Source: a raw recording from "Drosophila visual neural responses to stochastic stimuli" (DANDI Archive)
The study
The authors image neurons of the motion-detection circuit in the optic lobe of living fruit flies during visual stimulation. They alter ion channel expression in single cell types to ask how input timing sets the speed tuning of direction-selective T4 (light edges) and T5 (dark edges) cells. Mi1 is one of the excitatory inputs to T4.

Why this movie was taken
It is one of many recordings and, by its label (T4T5_GC6f_Mi1), a genetic control: Mi1 driver, no manipulation; female fly. T4 and T5 express GCaMP6f, brighter when calcium rises; two-photon, 930 nm. Left: fluorescence, fixed contrast. Right: dF/F against each pixel's 25th percentile in this clip, -51.1% (black) to +586.0% (white), dim pixels damped. The clip is 0 to 59.69 s, 195 frames about 0.31 s apart, each averaging 4 raw frames (1-780 of 11199), assuming 13 Hz (a series header says 3 Hz). Stimuli and their times in this clip are not stored; scale and orientation are unknown. Frames appear already motion-corrected; black margins and jumps can remain, and 5 shifted raw frames were moved back. Stripes or uniform flicker are probably stray stimulus light. The clip was not chosen for its content and may be uneventful.

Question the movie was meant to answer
Does T4/T5 calcium signal change during the session in a control fly, and if so when and where in the field?

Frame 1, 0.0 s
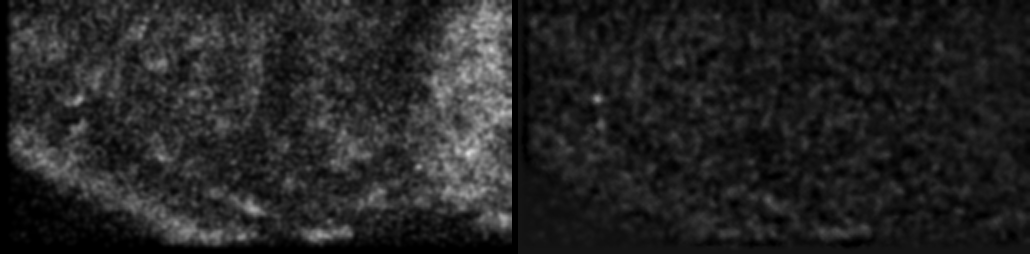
T4 and T5 cells are the first strongly direction-selective neurons of the fly's motion pathway. From other work, T4 dendrites in medulla layer 10 combine differently timed inputs from neighbouring columns, including fast excitation from Mi1, and respond to moving light edges; T5 dendrites do the same for dark edges in the lobula. Both send axons to the lobula plate, where four layers each carry one preferred direction. Depolarisation opens voltage-gated calcium channels, and GCaMP6f reports the resulting calcium within a few hundred milliseconds. Here Mi1 channels are unmanipulated, so any response should reflect normal input timing, the reference for the altered flies.

At the start, the T4/T5 population is close to rest. Resting GCaMP6f outlines a dense broad region at one side, a thin band along the tissue margin and a dimmer, mottled area between; these are probably neuropil packed with fine T4/T5 processes, but which part is dendrite or axon terminal cannot be assigned yet. dF/F is low and grainy almost everywhere, including the brightest tissue, so that brightness reflects expression and process density rather than activity. One small spot in the dim area, opposite the dense region, is modestly raised: possibly a single active terminal or dendrite, though one noisy frame cannot establish that.

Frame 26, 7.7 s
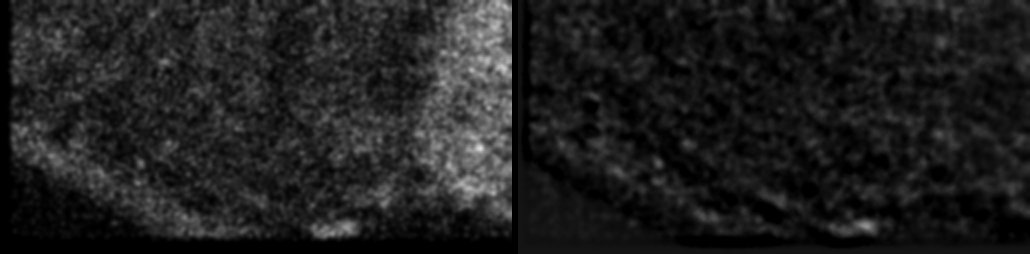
A small group of T4/T5 processes in the dense region probably had a brief calcium rise. A patch there began to brighten at 0.9 s, peaked near 3.1 s with the patch as a whole about 60% above its resting level, and was back close to its starting level by 4.9 s. The surrounding landmarks shifted only slightly during the rise, and the fall was nearly complete before the tissue moved, so focus drift is a poor explanation. Local synaptic drive opening calcium channels in neighbouring terminals or dendrites would fit, but spontaneous activity is equally possible without stimulus times.

From about 5.2 s the tissue shifted and fine structures faded together, suggesting a slightly different plane. The raised spot noted at 0 s was one of a pair that persisted past 4 s and then faded with this shift, so it is more likely a fixed bright structure than an active terminal. The bright and dark streaks now along the margin likewise reflect displacement. The rest of the population stays near rest.

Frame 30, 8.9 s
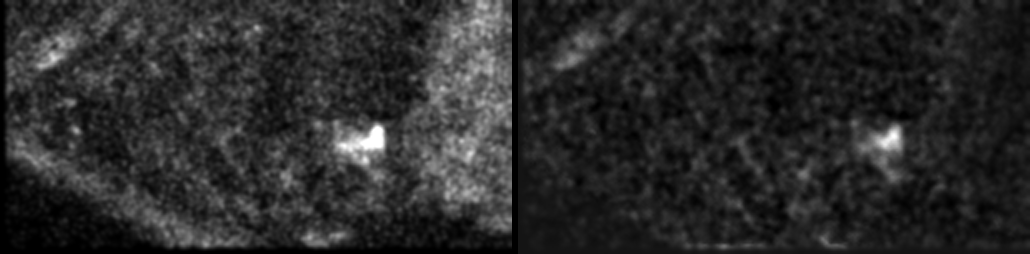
A local group of T4/T5 processes is now strongly active, the clearest calcium response so far. Through 8.3 s the population stayed at rest; by 8.6 s a compact patch in the dim area, just beside the dense region, brightened in fine branches, and by 8.9 s it had merged into an intense signal with dF/F of several hundred percent. A fainter, elongated band rose with it in the dim area's far corner, while the dense region barely changed, so the drive is spatially selective.

The tissue had already moved back to its usual position by about 8.0 s and was steady through 8.9 s, so this onset is calcium entry rather than a structure coming into focus. T4/T5 processes are retinotopic, so an edge crossing a small part of visual space could drive such a patch; the second could be another column group or layer. Which stimulus drives them is still a guess.

The margin streaks at 7.7 s disappeared by 8.3 s as the tissue moved back, supporting displacement.

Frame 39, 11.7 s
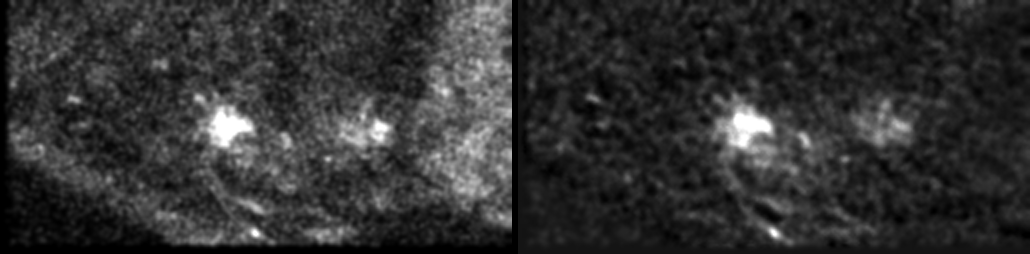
Calcium activity in the T4/T5 population passes between groups of processes, as expected if drive sweeps a retinotopic map. The group beside the dense region weakened by 9.2 s as its signal spread toward the nearby tissue margin. A separate group at the opposite edge of the dim area rose from 9.2 s, peaked near 9.8 s and had faded by 11.1 s.

Activity then began near the margin at 10.5 s, brightened by 11.1 s and moved deeper, becoming the strongest so far at 11.7 s and leaving only faint signal behind it. A second front ran inward alongside it: the group beside the dense region relit near the margin at 10.8 to 11.1 s, was intense at 11.4 s and was already deeper, and weaker, at 11.7 s. Two bands of processes are thus recruited in step. The tissue shifted at 11.7 s, so the light-dark streaks near the margin are partly displacement, but landmarks moved far less than either front.

Stray light outside the tissue has roughly doubled since 8 s, as if a bright area were spreading over the stimulus screen. A moving light edge, driving mainly T4, is therefore probable. The dense region shows only a slight change.

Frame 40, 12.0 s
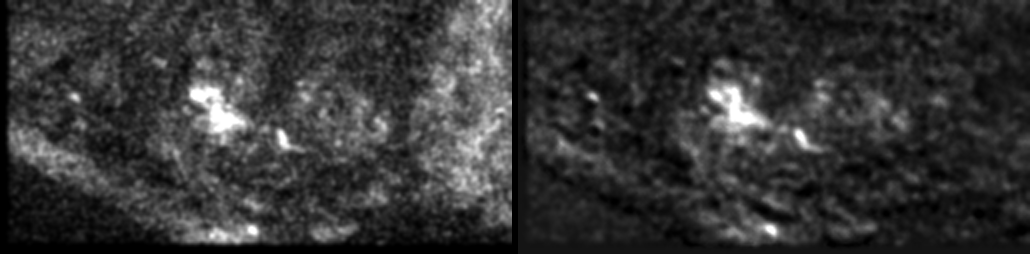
The strongest T4/T5 response keeps moving deeper, away from the tissue margin. Within one 0.3 s frame, calcium fell in the processes on the margin side of the group and rose in a forked set of branches on its deeper side, while the middle stayed intense. This overlap fits neighbouring columns being recruited in turn, with GCaMP6f still reporting calcium in those just driven. The fixed bright spots moved much less than the activity did, so sideways tissue motion cannot explain the advance, although the margin's altered appearance means a small focus change may contribute to the branch shapes.

A short hooked process between this group and the dense region also brightened sharply. It may be a single axon or dendrite segment with its own calcium rise, or one brought into focus. The second front, beside the dense region, has also moved deeper, but its calcium is now weak and spread over many fine processes. The two fronts advancing together fit one edge crossing the same part of visual space, read out by two sets of T4/T5 processes; stray light outside the tissue is still rising, as a light edge would cause.

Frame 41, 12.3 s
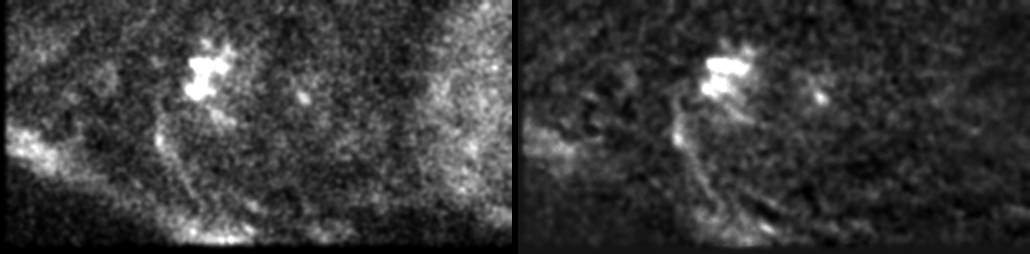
The intense T4/T5 response continues deeper, away from the margin. Calcium signal has fallen in the processes that formed its margin-side half at 12.0 s, leaving a weak tail, while two adjoining clumps on the deeper side are now the brightest. The tissue did not move with them, so a whole-tissue sideways shift is unlikely, and recruitment of neighbouring columns in turn still fits.

A separate patch has lit up at the margin itself, on the side away from the dense region, with dF/F of roughly 130% and local peaks above 300%. T4/T5 cell bodies lie in the cortex bordering the lobula plate (PMC6338461), so this band may hold somata or their fibres, but that is a guess.

The imaged plane also changed slightly: the small bright spots near the margin vanished, so some of the new clump shape may come from different processes entering focus. The hooked process is gone, and a round spot now lies deeper, in line with the advancing activity; it may be the next process in the series. A thin, curved neurite runs from the margin toward the active group, brighter than at 11.7 and 12.0 s, where it was already faintly visible. It could be an axon or cell-body fibre carrying calcium, or may have come into focus.

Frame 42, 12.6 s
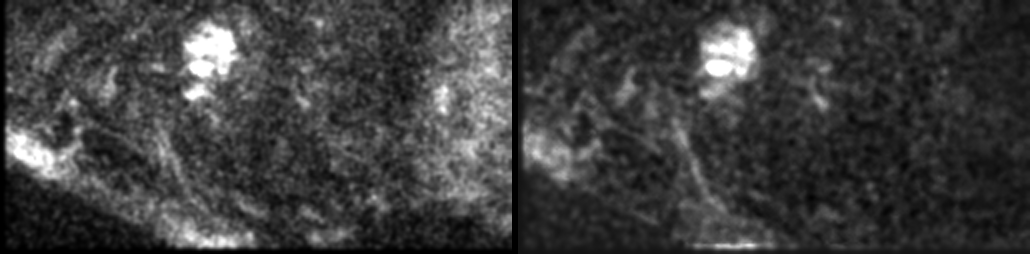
The T4/T5 response advances again, and calcium is now high in a broader, rounded cluster of processes farther from the margin. The clump nearest the margin at 12.3 s has fallen to a weak remnant, the deeper one is still bright at about the same place, and several new bright lobes have risen just beyond it. The curved neurite from the margin has barely moved, so the advance is not simply sideways tissue motion. Successive recruitment of neighbouring processes, with calcium clearing behind, still fits. The lobes are probably separate terminals or branches of adjacent cells.

The separate patch at the margin has strengthened to about 210% dF/F, and a fine strand now links it with the tissue inside. It is far from the travelling cluster, so a second group of T4/T5 structures is active at the same time. The neurite persists but has lost its brightest bead and looks straighter, so it is probably a real fibre; whether its calcium changed is unclear. The dense region changes little. Stray light outside the tissue has now climbed to about three times its level at 8 s, which supports a spreading bright area and a light edge as the drive.

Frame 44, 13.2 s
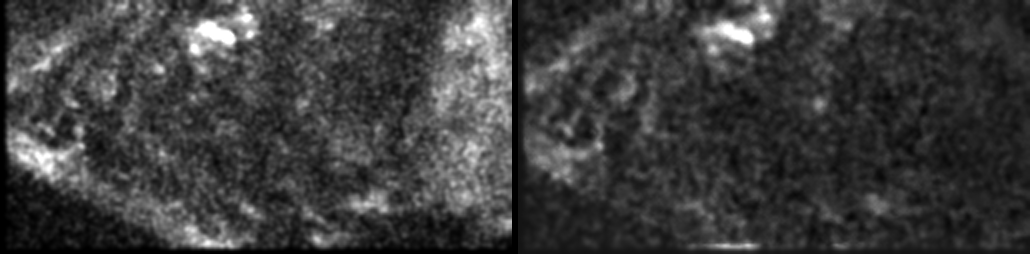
The T4/T5 response keeps moving away from the margin and is now shrinking within the imaged field. By 12.9 s calcium had fallen in the processes on the cluster's margin side, while its core stayed intense and a new lobe rose just beyond it. By 13.2 s most of the rounded cluster had faded, leaving one bright elongated clump, a small spot and a weaker deep lobe. The image held still from 12.6 to 13.2 s, which again favours successive recruitment with calcium clearing behind the active front. Because the remaining activity lies against the edge of the field, the wave may be ending or passing out of view.

The separate patch at the margin peaked at 12.9 s, at about 220% dF/F, and is now declining. Its smooth rise and fall in place over about 1.5 s looks like a calcium transient.

The curved neurite broke into faint patches by 12.9 s and is now essentially gone. With the tissue steady, falling calcium is at least as likely as loss of focus. The dense region, quiet during the approach, has brightened diffusely by roughly a quarter, most clearly in its deeper part, once stray light is allowed for. That may be weak calcium entry, small beside the several hundred percent in the travelling group.

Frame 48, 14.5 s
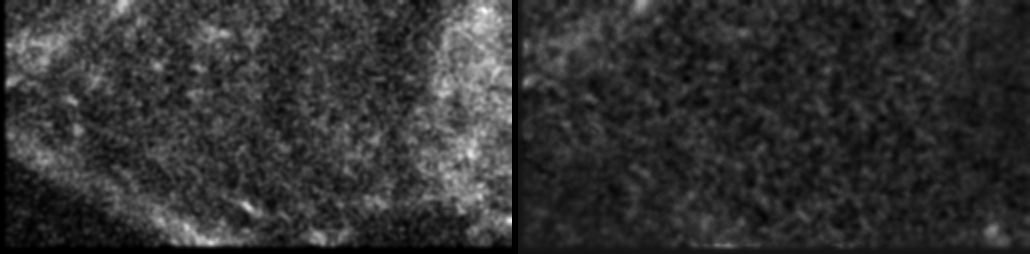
The travelling T4/T5 response has ended, and the population is nearly back to rest. Calcium in the last active processes fell quickly and in place: the elongated clump shrank and dimmed by 13.5 s, was weak by 13.8 s and had essentially disappeared by 14.2 s. The tissue did not move, so focus loss is unlikely. The course fits input ceasing, calcium channels closing, and buffering and pumps clearing calcium, with GCaMP6f unbinding adding some lag. The margin patch decayed over the same second.

One group outlasted it. In the dim area's far corner, oblique bands that had also been active near 9 s rose again, peaked at 13.8 to 14.2 s and are now fading. Their slow, repeated rise at one place without tissue movement favours calcium over displacement. A small spot at the dense region's corner is modestly raised from 13.8 s, possibly weak local activity.

Stray light outside the tissue has levelled off at about three times its starting value. The cells fall silent while the screen apparently stays bright, as expected of motion detectors driven by a passing edge rather than by steady light.

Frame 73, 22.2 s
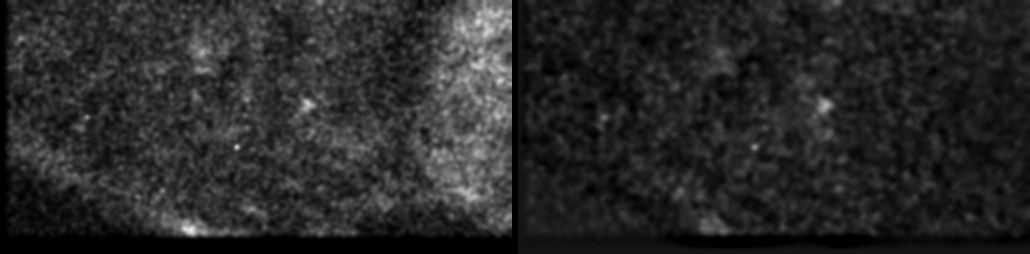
The T4/T5 population stays near rest for most of this interval, with no travelling response. Stray light outside the tissue remains high and steady until about 21 s, so the screen is probably uniformly bright, and direction-selective cells have no moving edge to signal. The weak signal at the dense region's corner was gone by 16.9 s.

One short, elongated process in the dim area brightened from 16.3 s, peaked near 17.2 s at about 300% dF/F and was dark by 17.8 s. Nearby landmarks stayed put, so a local calcium rise in a single branch or terminal is plausible, perhaps spontaneous. The pair of spots persisted through 20.9 s while the population rested, supporting a fixed bright structure.

By 21.5 s a small spot with a faint halo is raised in the middle of the dim area, and it is still visible at 22.2 s. Stray light begins to fall at the same time, so this may be the first cell group to respond to a darkening screen. The spot pair has nearly vanished by then, so a plane change could also explain it.

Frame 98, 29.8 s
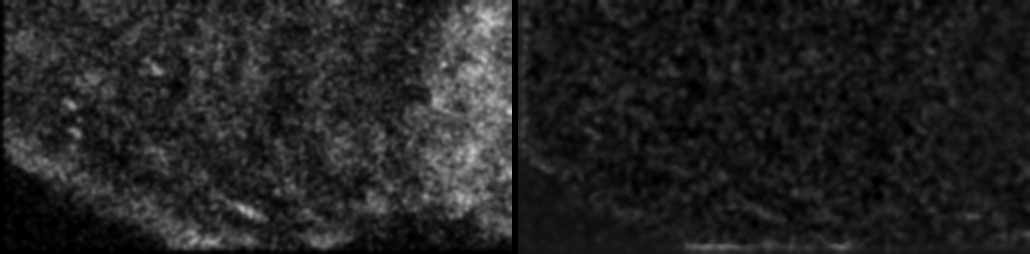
A second strong T4/T5 sweep runs from the margin inward, and the population then returns to rest. Calcium rose in a process at the margin at 22.8 s and in neighbouring, deeper groups in each following frame; by 24.9 s the front lay near the field's edge opposite the margin, and by 25.5 s only a weak remnant was left. It kept the direction, and roughly the speed, of the sweep at 11 to 13 s, and used largely the same strip of processes. A second front beside the dense region moved inward in parallel from about 23.4 s. One short, deep process was active from about 23.1 s, before the main front reached it. The tissue shifted slightly at 23.1 to 23.7 s, which explains some streaks but neither the steady advance nor dF/F of several hundred percent.

This time stray light outside the tissue fell, from about 21 s to 27 s, as if a dark area were spreading over the screen. A dark edge moving in the earlier direction, driving mainly T5, is the probable cause.

From 26 s the population is quiet. The returning spot pair and a slender process near the margin stay visible with little dF/F, so they are probably fixed structures. The bright line at the field's edge is a displacement effect.

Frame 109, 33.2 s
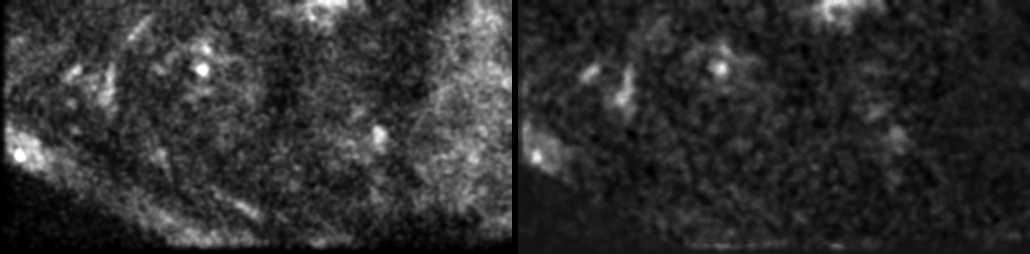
T4/T5 calcium rises in several places at once, after rest through 31.4 s. A diffuse band appears at 32.0 s in the dim area's far corner and resolves into oblique strands by 32.6 s, when a spot beside the dense region also brightens. By 33.2 s there are separate signals in a patch at the margin, in two short processes, in a haloed spot and, strongest, at the field's edge opposite the margin. The spot pair and slender process barely move, so a whole-tissue shift is unlikely, and the dense region changes little.

The curved neurite seen at 12 s also lights again at 32.3 to 32.9 s, in the same place and as two or three parallel strands, and at 32.6 s shorter parallel curves cross the dim area. These are probably neighbouring thin fibres carrying calcium together. Blur from movement within the averaged frames is less likely, since nearby fixed structures stay single and in place.

Stray light outside the tissue starts to climb from about 32 s, as it did from 8 s, and the same places light first: the far corner, the group beside the dense region and the field's edge. A light edge entering the field of view, driving mainly T4, probably explains this scattered onset.

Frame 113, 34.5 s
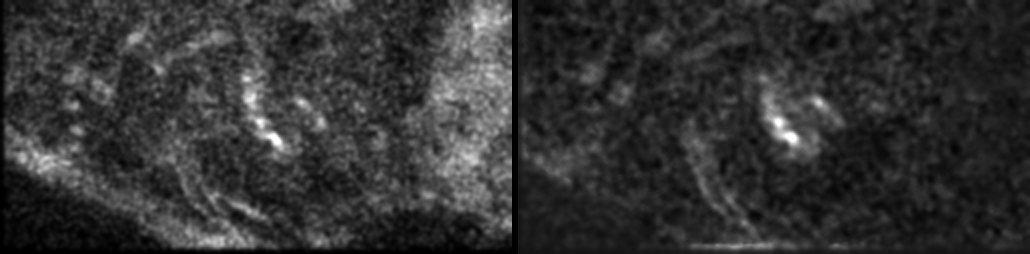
T4/T5 activity gathers from scattered patches into one intense group that moves from the field's edge toward the margin, opposite to the sweeps at 11 to 13 s and 23 to 25 s. The edge signal spreads at 33.5 s into a diffuse, branched zone. By 33.8 s a compact clump is active nearer the margin; this becomes lobed and brighter at 34.2 s, then gives way by 34.5 s to beaded processes still closer to the margin, while the starting zone fades. The slender process near the margin hardly moves, so whole-tissue shift is a poor explanation, and the changing branch pattern fits different processes being recruited in turn.

The new route is a strip beside the one used by the inward sweeps, a little nearer the dense region, with only part of its area shared. In the lobula plate, T4/T5 terminals with opposite preferred directions fill adjacent layers (PMC5582866), so a light edge moving the other way, exciting the oppositely tuned T4 cells, would do this. Stray light outside the tissue is still rising, as a light edge requires.

The margin patch, active during the first sweep too, peaked at 33.5 s near 200% dF/F and is declining. The curved neurite relights at 34.2 s and looks doubled at 34.5 s, probably as two neighbouring fibres. The dense region changes little.

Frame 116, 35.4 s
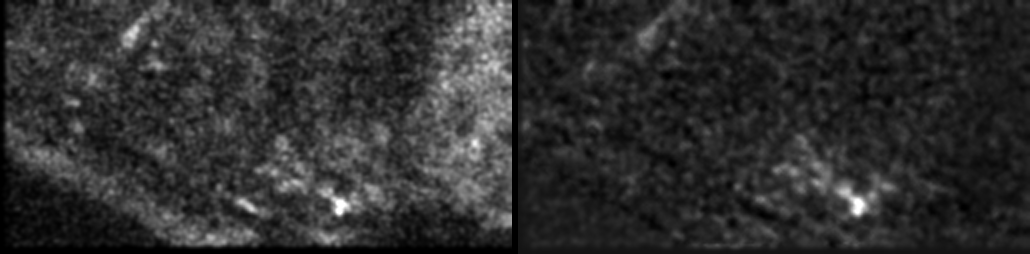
T4/T5 activity continues toward the tissue margin, recruiting one group of processes after another. At 34.8 s calcium peaks in a dense clump with a separate round spot, just margin-ward of the beaded processes, which have faded. By 35.1 s the clump has weakened without moving, the spot persists and faint signals appear beyond it. By 35.4 s only weak, diffuse signal remains there, while a forked clump close to the margin is strongest. Because the clump and spot held position while dimming, and the slender process near the margin stayed put, each group shows its own calcium rise and clearance. A light edge sweeping across the retinotopic map fits, and its speed across the tissue is close to that of the earlier sweeps.

The curved neurite, still doubled at 34.8 s, is nearly gone by 35.1 s with no shift of the tissue, so a fall in its calcium is the simpler reading. It also accompanied the 12 s response. A short process far from the wave is modestly raised from 35.1 s, perhaps a separate response. The dense region stays near rest.

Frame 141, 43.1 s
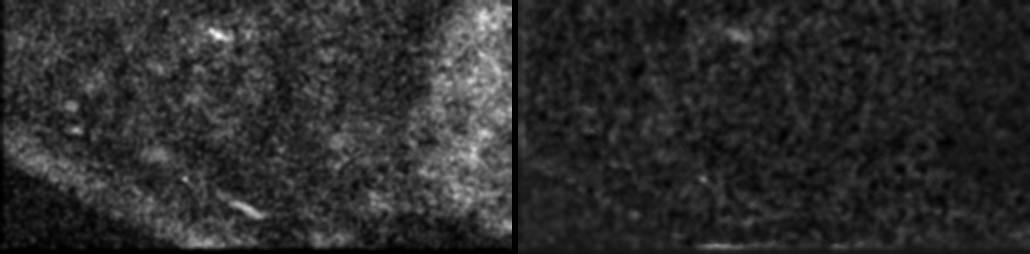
The T4/T5 sweep has ended at the tissue margin, and the population returns to rest. Calcium in the forked clump and the diffuse processes behind it cleared by about 36.3 s, leaving one weak spot slightly closer to the margin that was gone by 37.8 s. The slender process and the spot pair stayed in place, so the loss fits input stopping and calcium being pumped out better than a focus change.

A second, weaker response outlasted it. The short process far from the wave broadened into several oblique strands at 36.6 s, and by 37.8 s the raised signal lay in fainter strands shifted toward the nearby margin; all were gone by 38.8 s. This is probably neighbouring fibres driven in turn, in a separate part of the map; the fixed spots stay single, so blur from movement is unlikely.

Stray light outside the tissue levels off near 37 s and stays high, so the screen is probably uniformly bright, and the field is quiet until 42.8 s. Then one short process in the dim area, the one active near 17 s, is modestly raised again through 43.1 s. Both events came during steady bright light, so they may be spontaneous or a response to something small. The dense region stays near rest.

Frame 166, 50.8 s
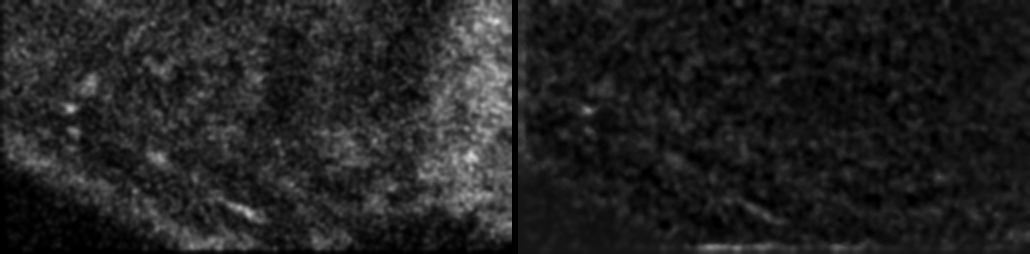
T4/T5 cells carry another sweep toward the margin, weaker than the one at 33 to 36 s. The short process active at 43.1 s is still modestly raised at 44.3 s and dark by 44.9 s. At 45.5 s a bright spot sits at the field's edge. By 45.8 s a beaded clump is active just inside it; at 46.2 to 46.5 s this becomes a compact, ring-like group closer to the margin, with a second group between it and the dense region. Both then spread into faint processes nearer the margin by 47.1 to 47.4 s, and a row of bright beads appears at the margin at 47.7 s. Peak dF/F is above 300%, so this is a real response.

The tissue also shifted, most strongly at 47.7 s, and the spot pair was lost meanwhile, so some of the weakness and the long streaks at 47.7 s are imaging effects. They do not explain a steady advance lasting two seconds.

Stray light outside the tissue fell from about 44.5 s to 49 s. A dark edge moving in the direction of the 33 to 36 s sweep, driving mainly T5, probably caused it.

From 48.3 s the population is quiet. The slight dF/F at 50.8 s in one spot of the pair and in the slender process probably reflects these fixed structures. The dense region shows no clear response.

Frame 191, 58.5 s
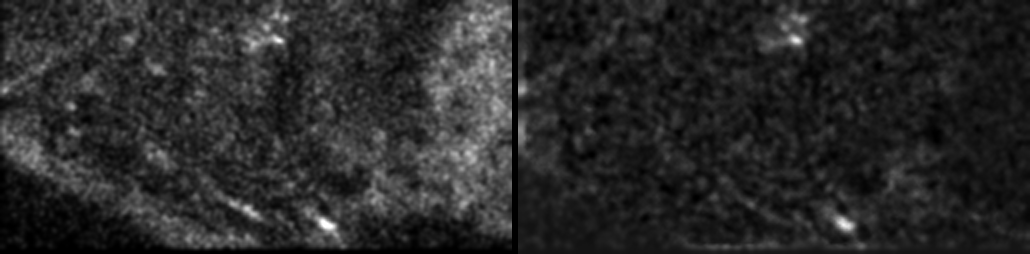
The T4/T5 population rests through 56.0 s, then enters another bout of activity in several separate groups. A pinpoint near the margin at 52.0 s is too small and brief to count as a response. From 56.9 s calcium is raised beside the dense region, and by 57.2 s also in a small patch near the margin and in an elongated process across the dim area. The margin patch far from the dense region joins at 57.2 to 57.8 s, more weakly than before, at about 75% dF/F. A lobed cluster lights at the field's edge opposite the margin at 57.8 s. By 58.5 s most of these have faded; the strongest signals are now a compact process at the margin and what remains of the edge cluster.

The slender process stays in place and the spot pair remains faintly visible, so local calcium entry explains this better than a whole-tissue shift. The order repeats that at 8.6 to 10.8 s: first the group beside the dense region, then the edge cluster, then processes at the margin. Stray light outside the tissue begins to climb from about 57 s, as it did then, so the same light-edge stimulus is probably being shown again. The dense region stays near rest.

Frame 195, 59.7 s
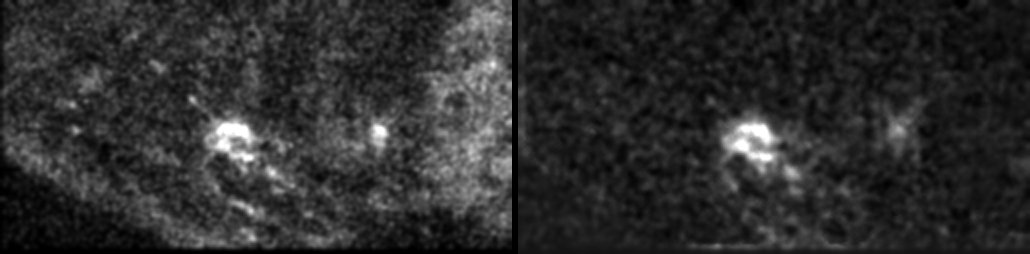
T4/T5 cells carry another strong sweep from the margin inward, the direction seen at 11 to 14 s and 23 to 25 s. The margin process active at 58.5 s lengthens by 58.8 s and is replaced by a deeper clump at 59.1 s. At 59.4 s part of that clump is still bright in place while new branches light beyond it; by 59.7 s these give way to an intense, ring-like cluster, with weak remnants behind. The slender process and spot pair hold position, so staggered calcium entry and clearance in successive processes fits better than tissue shift. The front runs along the strip used by the first inward sweep and is, so far, about as fast.

The edge cluster opposite fades by 59.1 s without spreading inward, while a second, weaker group beside the dense region rises from 59.1 s and moves inward alongside, as in both earlier inward sweeps. Stray light outside the tissue is well above its level at 56 s, so a light edge repeating the first one, and driving mainly T4 of the same preferred direction, is the probable cause. The dense region itself stays near rest. The clip ends mid-response, so this sweep's decay is not seen.

